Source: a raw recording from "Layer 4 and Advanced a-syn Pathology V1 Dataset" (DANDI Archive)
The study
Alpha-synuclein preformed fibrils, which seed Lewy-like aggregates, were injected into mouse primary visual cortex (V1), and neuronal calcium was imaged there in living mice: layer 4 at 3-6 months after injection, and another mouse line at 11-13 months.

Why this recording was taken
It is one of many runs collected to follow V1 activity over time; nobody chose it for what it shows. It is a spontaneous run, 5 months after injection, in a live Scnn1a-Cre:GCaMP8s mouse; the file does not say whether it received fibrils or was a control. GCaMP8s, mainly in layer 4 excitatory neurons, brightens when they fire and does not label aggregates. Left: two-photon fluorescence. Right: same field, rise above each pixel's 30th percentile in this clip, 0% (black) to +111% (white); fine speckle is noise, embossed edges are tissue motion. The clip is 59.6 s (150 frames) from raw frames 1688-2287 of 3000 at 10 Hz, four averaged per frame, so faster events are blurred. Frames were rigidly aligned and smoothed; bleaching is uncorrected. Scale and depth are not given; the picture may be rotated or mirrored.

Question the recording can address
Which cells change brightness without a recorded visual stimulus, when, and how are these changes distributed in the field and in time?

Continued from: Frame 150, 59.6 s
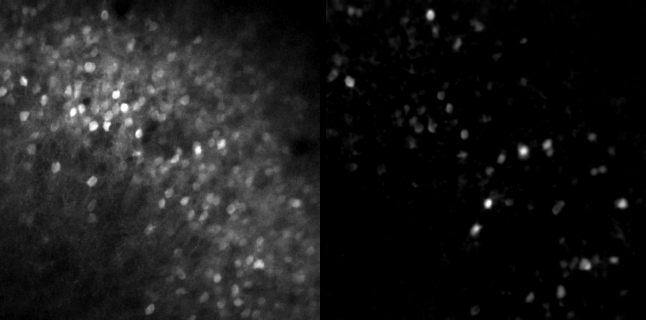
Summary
Layer 4 excitatory neurons in V1 combine thalamic drive with local excitation and inhibition, so they can fire without a stimulus; spikes admit calcium, which GCaMP8s reports. For this minute, small, changing subsets were active while most labelled somata stayed near baseline. Two dense-cluster neighbours led at 0.0 s, then a larger cluster group fired in turn from about 11 to 18 s. The isolated neuron below the band was raised from about 14 to 31 s with a brief dip near 20 s, overlapping stacked cluster neurons near 28 s. Activity shifted to an edge-cut neuron beyond the cluster and to the far end by 32-40 s, to an upper-edge neuron at 46-51 s, and to a row beyond the vessel gap at 57-59 s. Neurons in each group started and stopped separately, suggesting at most a loosely shared drive. Brief diffuse rises come in two kinds. Several (including 6.8, 8.4, 24.0, 25.2 and 43.2 s) add light over quiet somata and between them alike, without loss of cell outlines, so brief dendritic and axonal calcium is more likely than a depth shift, though an optical change is not excluded. Others (28.0, 45.6, 57.2 s) blur or displace cells and include movement. The largest depth displacement is at 46.8-48.8 s.

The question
The movie answers this partly. Scattered somata across the band brighten in staggered episodes, from about a second to over ten seconds, with no convincing population-wide somatic burst. The sampled frames show different leading sets: cluster and far-end neurons at 0.0 s, the isolated neuron at 24.0 s, the stacked pair at 28.4 s, the edge-cut neuron and far-end pair at 37.6 s, upper-edge and mid-band neurons at 46.4 s, and the row beyond the gap and inner-edge cells at 59.6 s. Several rises outlast motion, making firing likely. The diffuse signal repeatedly rises 10-15% for a frame or two across the band, a possible brief shared input that somata do not jointly follow. Depth shifts after about 37 s, and especially near 47.6 s, leave weak responses uncertain, and 0.4 s averaging hides spike timing. A missing stimulus record does not identify the drive, and unknown treatment prevents any conclusion about fibrils.

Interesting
1. Some neurons stay active for many seconds, including the isolated one (about 14-31 s, with a dip), the lower stacked cell (about 28-41 s) and the edge-cut one (about 32-42 s). This could be repeated firing during normal spontaneous activity or unusual excitability. I am fairly confident of the raised calcium, not its cause. Spike inference on the 10 Hz data, targeted recordings and comparison of known fibril and control mice would test it.

2. Active neurons sometimes group locally: the cluster (11-18 s), the far end (36-39 s) and the row (57-59 s). Shared thalamic input or recurrent excitation could recruit them; so could chance. Confidence is low to moderate. Correlation against distance over the full run, with time-shuffled and motion-corrected controls, would test this; silencing thalamic input could separate sources.

3. The band-wide diffuse flashes are short and mostly leave the cells in place. They could be shared dendritic and axonal calcium, known to be coherent across layer 2/3 of V1 (PMC5519560), or a fluctuation in collected light; some, such as 24.0 s, end faster than expected for GCaMP8s. Confidence in the flashes is high, in their cause low. A second, calcium-independent fluorophore, the unaveraged 10 Hz frames and simultaneous pupil or running records would distinguish these.

